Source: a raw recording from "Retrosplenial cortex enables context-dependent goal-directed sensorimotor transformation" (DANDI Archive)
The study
Thirsty head-fixed mice learn to lick for water within 1 s of a brief (3 ms) deflection of one whisker, but only while one of two background noises plays (alternating every 20 trials). Licking after a 10 ms tone is always rewarded. The authors ask how context changes the flow of cortical activity from sensation to movement.

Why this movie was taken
It is one clip from a collection of sessions in calcium-indicator and calcium-insensitive control mice, not chosen for its content. Awake mouse RD052 (female, P84); left dorsal cortex through cleared skull, widefield, cells unresolved. GCaMP6f in layer 2/3 excitatory neurons (line inferred): brighter means more population calcium, but blood volume also alters brightness. One dF/F panel, -1.8% (black) to +3.8% (white), minus each pixel's 25th percentile; no haemodynamic or motion correction. Anterior right, lateral up, midline along the bottom; the top right corner is outside the brain and may flicker. 200 frames, 0.15 s each (15 raw averaged), 0-29.85 s. Events: 2.9 s whisker in pink noise (rewarded context), lick ~3.4 s, water; 10.0 s whisker, lick ~10.5 s, water; 20.1 s tone in brown noise (whisker unrewarded), lick ~20.5 s, water. Other movements are unlisted.

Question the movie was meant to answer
Does dorsal cortical brightness change around the whisker, tone and licking events, where and when, and does it also change at other times?

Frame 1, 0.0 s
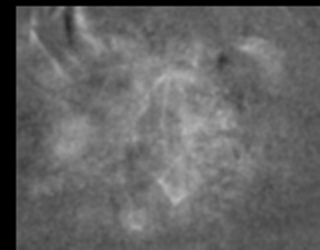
The dorsal cortex of this awake mouse is in a modestly and unevenly active state, almost 3 s before the first whisker deflection. The signal pools GCaMP6f calcium from many layer 2/3 excitatory neurons and their processes, so it reports local population activity, smoothed by the indicator's decay over several hundred milliseconds.

In other work, a whisker deflection reaches the contralateral barrel cortex through brainstem and thalamus, then spreads to secondary somatosensory cortex and whisker motor cortex. Licking engages frontal and orofacial sensorimotor areas, and movement in general recruits much of the dorsal cortex. The experiment asks how background noise changes whether a whisker signal is passed on toward licking; here both whisker deflections fall in the rewarded context, and the tone is rewarded in either.

Now, most of the cortex sits slightly above its own low baseline. Diffuse elevations lie in central cortex, probably somatosensory and adjoining motor territory, and in a rounded posterior patch, possibly visual cortex, while frontal cortex is flatter. No listed event explains this pattern, so it is probably ongoing activity or unlisted movement. The thin, sharp lines and the dark posterolateral streak look like vessels or skull edges, where blood volume or brain motion is likelier than calcium.

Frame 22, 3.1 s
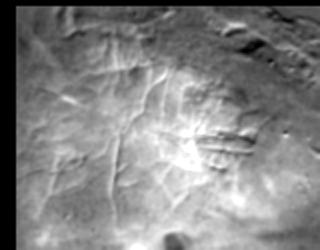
Within about 0.3 s of the whisker deflection, central and anteromedial cortex brighten together, but the brain moves at the same moment: vessels and surface edges turn into paired light and dark ridges. The mouse has therefore probably begun a body or face movement, before the lick detected at about 3.4 s. Medial frontal and midline brightness cannot be assigned to calcium here: a GFP control mouse shows a similar rise there 0.25–0.4 s after its cue, and calcium-insensitive fluorescence rises in these regions in other work (PMC8285666). Central sensorimotor calcium may contribute, but that cortex was already raised before the cue.

No clear barrel cortex response stands out. Lateral somatosensory cortex rises slightly at 3.0 s, before the ridges, by no more than its ordinary frame-to-frame fluctuation.

The strongest local activity in whisker somatosensory cortex precedes the stimulus. After a lull at 0.6 s it rises by 0.8–1.1 s with posterior cortex, holds a compact focus at 1.7 s, spreads laterally at 2.3 s and peaks near the barrel field at 2.6 s, about 0.3 s before the deflection. These flares come without ridges, so they are probably spontaneous, or driven by the mouse's own whisking, and the whisker signal lands on an already active area.

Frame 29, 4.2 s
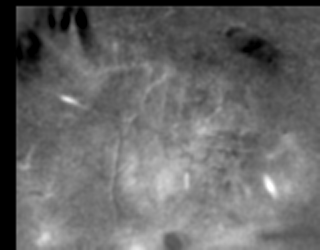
Sensorimotor cortex stays active through the lick and the start of reward, and the active site changes before it quiets. At 3.6 s the vessel ridges almost vanish, so the brain is near its usual position, yet a posteromedial patch stands at about 3.2%, against about 2% before the cue. At 4.1 s displacement is back to its 3.5 s strength, while the central focus is weaker (2.3 against 3.2%) and the posteromedial patch slightly stronger. Displacement alone cannot make those two sites go opposite ways, so population calcium is the likelier source.

The peak thus shifts posteromedially, from central cortex at 3.1–3.3 s to a patch nearer the midline at 3.6–3.9 s, possibly hindlimb or trunk cortex engaged by body movement and feedback. Whisker somatosensory cortex falls quickly meanwhile, from 2.7% at 3.0 s to 0.2% at 3.6 s, so its pre-cue activity has ended. Medial frontal cortex brightens again at 3.8–4.1 s, but together with the ridges, so displacement explains that best.

Dark, finger-like shapes at the posterolateral edge change too abruptly for neural activity; they are probably a paw, ear or fur blocking light, supporting vigorous movement. By 4.2 s the patch is fading, which fits waning firing plus GCaMP6f decay, although rising blood volume could deepen it.

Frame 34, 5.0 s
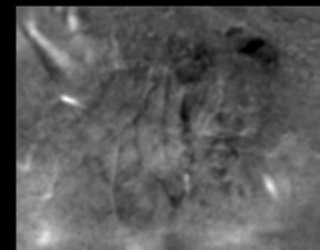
Sensorimotor cortex loses the rest of its lick-period elevation, and an absorbing blood signal probably now overtakes the calcium signal. The posteromedial patch breaks up by 4.5 s, while moderate brightness persists around it; the main drop comes between 4.7 and 5.0 s. By then dark branching lines cross central cortex, and darker patches lie around its medial and anterolateral parts.

Many of these lines are dark without an equally strong light partner, unlike displacement ridges, and their branching resembles surface vessels. In other work, active cortex dilates its arterioles within about 1–2 s, and the extra haemoglobin absorbs excitation and emitted light. The delay of about 2 s after the whisker deflection fits this and strengthens the earlier suspicion about blood volume, so the dimming cannot be read as neural suppression.

The posterolateral dark fingers give way to light–dark streaks by 4.8 s, so the obstructing object, still unidentified, has probably shifted. Residual movement may sharpen some vessel edges.

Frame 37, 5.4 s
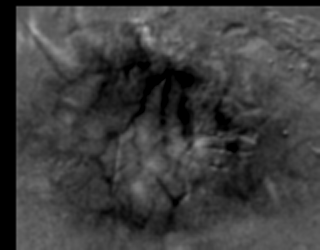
The cortex now shows two opposing processes side by side: surface vessels filling with blood and a brief new rise in neuronal activity. Branches converging on the lateral side of central cortex darken and widen steadily from 5.1 to 5.4 s, mostly without light partners, so displacement explains them poorly. Their layout suits middle cerebral artery branches, and dilation about 2 s after the whisker-and-lick activity would add light-absorbing haemoglobin; in awake mice, pial arteries reach their widest 1.3–2 s after a brief whisker stimulus (PMC7481125). This strengthens the vascular reading.

Between these branches and the midline, several patches brighten by 5.1 s, along with a small posteromedial spot. Population calcium in sensorimotor cortex is the likely source, perhaps from continued licking or limb movement, though no listed event coincides. A sharper anterior spot at 5.3 s is less secure, because the light and dark sides of the ridges swap then: the brain has moved past rest in the opposite direction. Spreading blood absorption may exaggerate the fade by 5.4 s.

The black anterolateral patch clears by 5.3 s as displacement reverses, so it was probably not part of the lasting blood response suggested earlier; movement is likelier.

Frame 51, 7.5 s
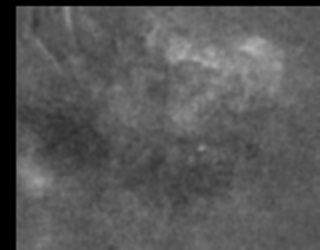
The blood response peaks and then clears, uncovering new patches of cortical activity without a listed event. Absorption spreads from the middle cerebral branches into anteromedial, probably motor, cortex by 6.2 s, about 3 s after the whisker deflection and lick. In other work dilation starts in arterioles and travels back to the pial arteries (PMC7481125), so the dark branches probably show first because they are large, not because dilation begins there; smaller vessels and veins may fill the tissue more slowly. Most branches pale by 6.8 s and are nearly invisible at 7.5 s, consistent with vessels returning toward resting volume. The abrupt lift from 6.2 to 6.5 s could be blood alone, since a GFP control recovers at least as fast.

Local activity changes place: patches between the branches at 5.7 s weaken, a compact posteromedial focus flares at 6.5–6.6 s and fades by 6.8 s, and a patch near whisker somatosensory cortex follows at 7.2 s. By 7.5 s, lateral cortex and the posterior edge are brighter. Movement ridges have largely gone, so displacement explains these poorly; spontaneous activity or small unlisted movements are likelier. The anterolateral patch, bright from 6.2 s, was already faintly bright before the first cue and lies near the brain's edge, so it is less certain.

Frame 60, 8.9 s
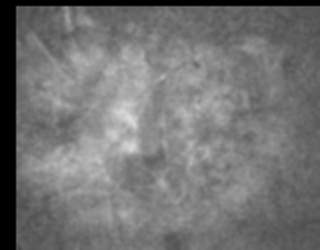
The cortex is generating its own activity between trials: local patches appear one after another, then a broader rise begins more than 1 s before the next whisker deflection, so it cannot be a response to it. An oval patch in posterior-central cortex, at the approximate position of whisker somatosensory (barrel) cortex, lights up at 7.8 s together with a patch near the posterior edge. Both fade by 8.0–8.1 s, and a posteromedial focus flares at 8.1 s. Posterior cortex dims at 8.4 s, then central and lateral cortex brighten at 8.7 s, and a strong band spans posterior-central to posteromedial cortex by 8.9 s.

The oval's territory is active again at 8.9 s, with a similarly sharp anterior border. This suggests that barrel cortex is recruited twice without a listed deflection, perhaps by the mouse's own whisking, though an overlying vessel could sharpen the edge. Clearing blood may lift the background, but such patches change too locally for that alone. Movement ridges stay weak, so shifting population calcium is likelier, driven by spontaneous activity, arousal or small unlisted movements.

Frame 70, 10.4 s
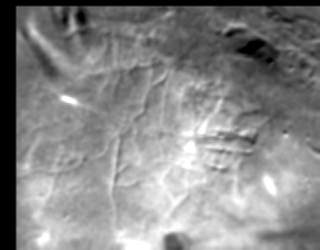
Spontaneous activity peaks and subsides before the second whisker deflection; the cortex then enters a state dominated by movement just before the lick. Posterior cortex brightens further at 9.2–9.3 s, with visual territory and a focus in whisker somatosensory cortex, the same oval as before, then fades by 9.9 s. The oval's sharp anterior border softens meanwhile, so a fixed vessel edge explains it poorly.

About 0.1 s after the deflection, no distinct barrel response stands out; whisker somatosensory cortex stays flat. From 10.2 s ridges line the vessels, and by 10.4 s anteromedial and midline cortex are very bright, so the mouse has probably begun moving. A GFP control brightens along the midline and frontal edge in the same way at its cues, so displacement or blood can account for that part. The central focus, nearer limb and orofacial sensorimotor cortex, may hold some calcium, but the two cannot be separated yet. The dark frontolateral patch returns as in the first trial, supporting a movement origin.

Thin medial branches are bright without dark partners from 9.2 to 10.1 s, no brighter than before the first cue, so they have probably just returned to resting volume.

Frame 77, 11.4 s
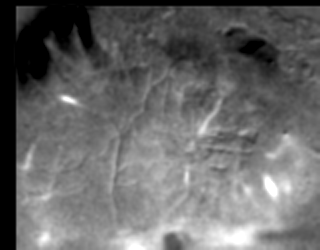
Sensorimotor cortex repeats the sequence of the first rewarded trial: activation around the lick, then a fade by about 1.4 s after the whisker deflection. At 10.7 s the ridges fade to about a third of their peak, yet central cortex stays bright around a compact focus, near 2.9% against 1.8% at the deflection. Population calcium therefore probably contributes here, driven by licking, reward and body movement. The midline brightness dims with the ridges and returns with them, so displacement probably dominates there. The frontolateral dark patch behaves likewise.

From 10.8 to 11.4 s the central signal declines, leaving a weak patch posteromedial to the focus, a fainter version of the first trial's shift. Firing is probably waning as GCaMP6f decays.

The dark fingers return posterolaterally from 10.7 s, as after the first lick, suggesting a recurring paw or ear movement. A lateral patch darkens by 11.4 s, possibly early blood filling, though movement remains plausible.

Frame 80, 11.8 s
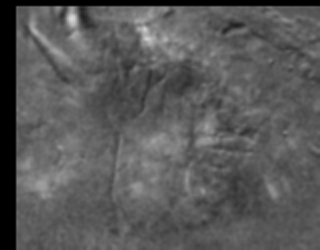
Sensorimotor cortex is settling after the lick as the brain swings past its resting position, about 1.8 s after the whisker deflection. A central vessel's light and dark sides swap between 11.7 and 11.8 s, and the midline and sharp anteromedial spots fade together, so the displacement of the lick period has reversed, while the posterolateral object withdraws.

When the ridges nearly vanish at 11.6–11.7 s, a diffuse lateral shadow spreads medially and posteriorly, which could be early blood filling. By 11.8 s branches within it look dark, but they do so as displacement reverses and are much fainter than the first trial's filled branches at this delay, so a vascular response is only possible here. The small lateral patch dark at 11.4 s has largely cleared, and movement better explains that one.

Central cortex still holds a compact focus, clearest at 11.7 s with almost no ridges and posterior to the lick-period focus, so lingering population calcium is likely. A posteromedial patch also rises by 11.8 s, perhaps from renewed body movement or spontaneous activity. Anteromedial dimming could be displacement, blood or falling calcium.

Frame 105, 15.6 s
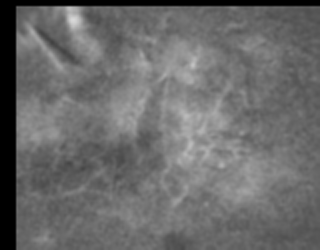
A delayed blood response probably peaks about 3 s after the second whisker deflection, then clears while local activity continues. The opposite displacement peaks at 12.0 s, and the lateral shadow has largely lifted by 12.4 s, when a central-anterior patch and a posteromedial one are bright. By 12.8–13.1 s a darkening covers central and anteromedial cortex with few ridges, matching the first trial's delay and supporting dilation rather than displacement. It is much shallower than the first, averaging about -0.4% against -1.3% in central cortex, and the branches stand out less, so either less blood arrived or ongoing calcium masks more of it.

Activity soon breaks through: a compact posteromedial focus flares at 13.5 s, probably in limb or trunk cortex. Posterior and central-lateral patches brighten at 13.8 s while anterior cortex stays dark; activity then appears posterior-centrally at 14.4 s and in central cortex by 15.0 s, probably spontaneous or linked to unlisted movement. By 15.6 s central branches are again bright without dark partners, no more than before the first cue, so the vessels have probably returned to resting volume. A posterior-central patch dims instead.

The anterolateral patch is strongest at 13.5 s and weak by 15.6 s. It was also bright before any trial and turned black with each movement, so it probably reflects the brain's edge settling rather than a trial response.

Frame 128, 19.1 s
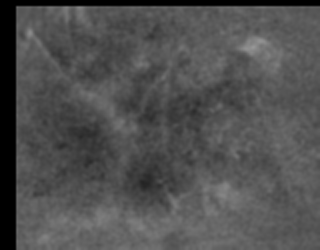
The cortex runs a short movement bout without a listed event, then another wave of activity, and falls into a widespread quiet state about 1 s before the tone. At 15.8 s ridges appear, the frontolateral edge darkens, and central cortex brightens; by 15.9–16.1 s the ridges fade while activity lies posteromedially, at the site active after the first lick. Movement probably drives this shift, and calcium is its likely source.

The patch fades by 16.4 s. A focus beside whisker somatosensory cortex flares at 16.5 s; central, lateral and posteromedial cortex follow at 16.8 s; then posterior cortex, probably visual and parietal, is bright from 17.0 to 17.9 s and dark by 18.5 s. A patch around whisker somatosensory cortex then flares at 18.6–18.8 s as posterior cortex stays dark. Ridges are few and the patches move from place to place, so changing population calcium is likelier than displacement or blood alone. Arousal or unlisted movement could drive it, as could the noise switch, whose timing is not listed.

Central branches stay slightly brighter than nearby tissue as darkness spreads at 19.1 s, unlike the dark vessels of the earlier blood responses, so low firing probably contributes. Their contrast has shrunk, though, and the delay of 3.3 s after the bout would suit some filling of tissue vessels.

The posterior focus ends along a bright branch, reviving a vessel contribution to its sharp border.

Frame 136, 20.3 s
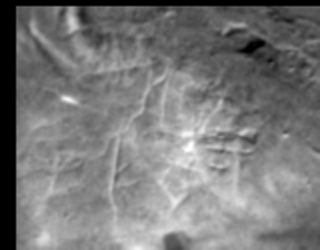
Cortex climbs out of its quiet state about 0.9 s before the tone, then enters the movement-dominated state of both whisker trials. A small posterolateral focus near auditory cortex and an anteromedial patch are up at 19.2 s, activity gathers among the central branches by 19.6 s, and posterior cortex, including visual and whisker somatosensory territory, brightens at 19.8 s. Without ridges, this is probably spontaneous or arousal-linked calcium, although the posterolateral focus borders a dark, mobile edge and is less certain. A compact posterior-central focus at 20.1 s coincides with the tone too closely to assign to it.

By 20.3 s, before the lick, central and medial cortex are bright and ridges line the vessels. No whisker was deflected, so the similar pictures at 3.1 and 10.4 s probably reflect movement and lick preparation more than whisker input. No separate auditory response can be isolated: auditory territory lies within view near the posterolateral edge, but it brightens only in the frame in which displacement also begins.

The anterolateral patch turns black at its own site, so displacement may also explain part of its slow brightening.

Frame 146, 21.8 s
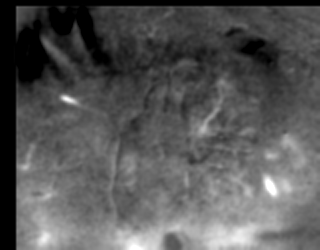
Sensorimotor cortex runs the rewarded-trial sequence again, this time without a whisker deflection. Central cortex stays broadly active at 20.7 s, just after the lick, although the ridges have nearly gone. By 21.0 s the activity has moved to a compact posteromedial patch, still with few ridges. Population calcium is therefore the likely source, and licking, body movement and reward can drive this shift without whisker input. The patch is probably limb or trunk cortex.

Central-lateral cortex brightens again by 21.3–21.5 s as ridges return, so renewed movement probably brings both activity and displacement. The sharp anteromedial oval and black frontolateral patch come and go with the ridges, pointing to displacement.

By 21.8 s central cortex has dimmed and the lateral middle cerebral branches have turned from light to dark. The delay, 1.7 s after the tone, fits early blood filling, but a 0.3 s reversal is fast for dilation alone. Movement probably contributes, as dark posterolateral fingers spread at the same time.

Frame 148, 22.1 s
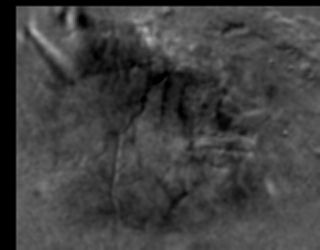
Blood is probably filling the lateral cortical vessels about 2 s after the tone, as the lick-period movement subsides. At 21.9 s most displacement ridges have faded, yet the middle cerebral branches are darker than before, and by 22.1 s they are darker still, mostly without light partners. This makes dilation likelier than the previous note allowed. With no whisker deflection in this trial, a similar delayed vascular response can evidently follow licking, reward and movement alone.

A medial branch and the tissue posterior to it darken too, so extra blood may be reaching medial cortex, although falling calcium would look similar. Tissue between the branches stays only modestly bright, perhaps with some lingering activity.

The midline and sharp anteromedial oval fade with the ridges, again fitting displacement. By 22.1 s paired lines reappear along an anterior-central vessel, and a bright branch nearby has partly turned dark, so some movement continues. The posterolateral fingers withdraw, probably as the obstructing body part moves away.

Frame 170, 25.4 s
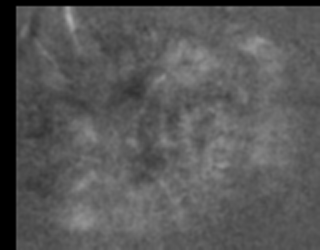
The tone trial's blood response spreads from vessels into tissue, peaks, then clears to reveal shifting local activity. The middle cerebral branches stay dark through 23.1 s, while shadow deepens anterior and medial to them. The tissue is darkest at 23.4–23.6 s, about 3.4 s after the tone and close to the 3 s delay of both whisker trials, and by 23.7 s the branches blend into it. A brief movement brings reversed ridges at 22.8 s, but they are nearly gone by 23.3 s as the darkness deepens, so displacement cannot explain it, and the response needs no whisker input. The darkness largely lifts by 24.3 s. Low firing may have deepened it and recovering calcium helped end it, but a GFP control clears almost as fast, so the speed does not prove it.

Sensorimotor calcium probably makes the compact focus at 22.6 s, which shifts medially by 23.1 s and then fades. A posteromedial focus, near the site active after the lick, flares at 24.3–24.6 s; posterior cortex, probably visual or parietal, follows at 24.6–24.8 s and is weak by 25.4 s. No listed event explains these, so spontaneous activity or small movements are likelier. The posterior patch again ends sharply near a branch, leaving a vessel or area border possible.

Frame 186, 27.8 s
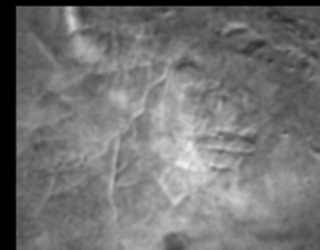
Cortex runs another bout of activity with no listed event, ending in a movement-like state much like those around the licks. A small movement probably starts it: at 25.5 s dark shapes return briefly posterolaterally as lateral and central cortex brighten. Activity continues around the middle cerebral branches at 25.8 s and reaches the posterior edge as an arc by 26.1 s. It weakens by 26.6 s, and medial-posterior cortex brightens at 27.0 s. Ridges are few, so spontaneous or arousal-linked calcium is likely.

A central-medial focus, probably sensorimotor, is up by 27.3 s and much brighter at 27.8 s, when ridges appear across the field. Its earlier start suggests that calcium contributes and may accompany movement preparation, though displacement may inflate the later peak. Such a picture without a listed stimulus or lick strengthens the movement reading of the trials. The anterolateral patch also gives way to light–dark ridges.

Medial and central branches are bright by 25.8–26.1 s, about 6 s after the tone. They stand out no more than before the first cue, so this fits a return to resting volume, and gives no sign of narrowing beyond it.

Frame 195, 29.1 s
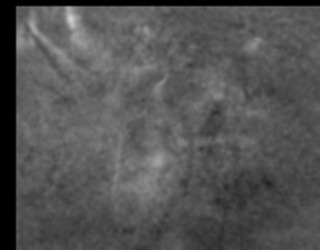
Sensorimotor cortex runs the lick-like sequence again with no listed stimulus, lick or reward, then darkens abruptly. Ridges and midline brightness peak at 27.9 s, but by 28.2–28.4 s the ridges have nearly gone while the central-medial focus stays above 3%, so population calcium is its likely source. This supports the suggestion that calcium contributed to the earlier rise.

Activity extends posteromedially by 28.5 s and concentrates there by 28.8 s, probably in limb or trunk cortex, as clearly after the first lick and more weakly after the others. The brain meanwhile swings past rest in the opposite direction, with reversed ridges at 28.5–28.8 s, so the body is probably still moving. Movement and its feedback can therefore probably drive this shift without a cue, though an unlisted lick remains possible.

The patch almost vanishes by 29.1 s, falling from 3.6 to 0.7% in 0.3 s. Firing has probably dropped and GCaMP6f is decaying, while the central branches lose their brightness over the same frames, so blood filling may already be starting. Anteromedial cortex darkens diffusely too.

The black frontolateral patch outlasts the ridges at 28.2 s, so tying it strictly to them was too simple.

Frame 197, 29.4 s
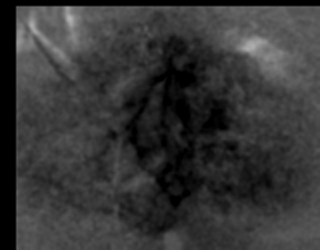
Blood is probably filling the middle cerebral branches again, now with no cue, listed lick or reward before it. By 29.4 s the branches converging on lateral-central cortex are black and continuous, mostly without light partners, so displacement explains them poorly. A branch still half bright at 29.3 s suggests some residual displacement just before. The delay, about 1.6 s after ridges appeared at 27.8 s, matches that of the trials, so movement and its accompanying cortical activity can probably drive this vascular response alone. In other work even brief twitches dilate cortical arteries in head-fixed mice (PMC8802326).

Central and anteromedial tissue darkens along with the vessels rather than about a second later, and the posteromedial patch fades further. Low firing may contribute, but a GFP control loses a similar amount across the cortex within 0.3 s, so blood absorption could account for most of it.

Medial posterior cortex dims less. The anterolateral patch brightens as the centre darkens, as at 6.2 and 13.1 s, but only back to its level before the first cue, so much of this is recovery from its darkening during movement; its source stays unclear.

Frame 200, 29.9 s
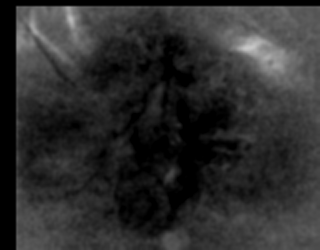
Blood absorption is probably spreading from the middle cerebral branches into the surrounding cortex, while posterior cortex falls quiet. By 29.6 s the branches merge into a black central area, about 1.8 s after the unlisted movement began. Central tissue began to darken 1.5–2 s after movement began in the first and tone trials too, and within 2 s in a GFP control, so this timing suits blood alone, though low firing may add to it. A wedge between the branches lightens by 29.7 s, perhaps as some calcium recovers. The black is at the display floor, so its true depth is hidden.

Posterior, probably visual, cortex dims last, at 29.7–29.9 s, away from the main branches. This resembles the quiet state at 19.1 s, though blood may contribute. The anterolateral patch brightens further, again opposite to the centre, and a small medial focus at 29.9 s is too brief to interpret.

Overall, the cortex changes broadly around all three cued licks, but a similar movement, calcium and blood sequence also runs without a listed event, so no separate whisker or tone response can be isolated.

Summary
Dorsal cortex combines three overlapping processes: layer 2/3 population calcium, brain displacement during movement, and slower blood-volume changes. Before the first cue and between trials, local patches rise and fade without a listed event. Several lie at the approximate site of whisker somatosensory cortex (2.6, 7.8, 9.2 s) or in visual territory (17.1–17.9, 24.8 s), probably from spontaneous activity, arousal, self-driven whisking or small movements.

After each cue, in the frames at 3.1, 10.2–10.4 and 20.3 s, central and medial cortex brighten as displacement ridges line the vessels. A GFP control mouse brightens along the midline and frontal edge in the same way, so that part need not be calcium. When the ridges fade (3.6, 10.7, 20.7 s), a compact central or posteromedial focus remains, so sensorimotor calcium is its likely source. About 2 s after the first whisker cue and the tone, middle cerebral branches darken (4.7–5.4, 21.8–22.1 s), and tissue is darkest about 3 s after every cue (6.2, 13.1, 23.5 s), more shallowly in the second trial, probably as vessels dilate; the GFP control darkens on the same schedule. The sequence recurs from 27.8 s without a listed event, ending in a dark centre at 29.9 s, and a shorter bout runs at 15.8 s.

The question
The movie answers this partly. Brightness clearly changes around all three events: central and medial cortex rise within about 0.3 s of the cue, a central to posteromedial focus stays active around the lick, then cortex darkens centrally and, clearly in two trials, along the lateral vessels (5.4–6.2, 13.1, 22.1–23.5 s). It also clearly changes at other times (2.6, 8.9, 15.8–15.9, 17.1–17.9, 24.8 s), and most tellingly at 27.8–29.9 s, when a lick-like sequence runs without a listed event. No separate whisker or tone response can be isolated: whisker somatosensory cortex rises no more after either deflection than it fluctuates before, movement begins almost at once, and blood is uncorrected. With both whisker trials rewarded and no unrewarded whisker trial, the effect of context cannot be judged.

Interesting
1. Sensorimotor activity moves posteromedially after the licks (3.6–3.9, 21.0 s; faintly at 11.4 s) and after unlisted movement (15.9, 28.8 s). Limb or trunk movement and its feedback may follow an orofacial phase. Moderate confidence in the shift, low in its cause. Test with motion-registered imaging, body-part video and mapped limb and orofacial areas.

2. Blood filling follows movement with or without a cue, about 1.6–2 s later in the large branches. The branches look bright again between trials (15.6, 25.8–26.1 s), but no more than before the first cue, so this is recovery rather than evidence of constriction. Fairly confident in dilation; rapid fades and lifts cannot be credited to firing, because the GFP control shows them too. Test with haemoglobin-sensitive reflectance and vessel-diameter imaging.

3. An anterolateral patch near the brain's edge is bright at rest (0–3 s), turns black with each large movement and is brightest as the centre darkens (6.2–7.0, 13.5, 29.7–29.9 s). It does the same in another clip of this mouse, so displacement or an edge effect is likelier than frontal or orofacial activity. Low to moderate confidence. Test whether it persists after registration and haemodynamic correction.

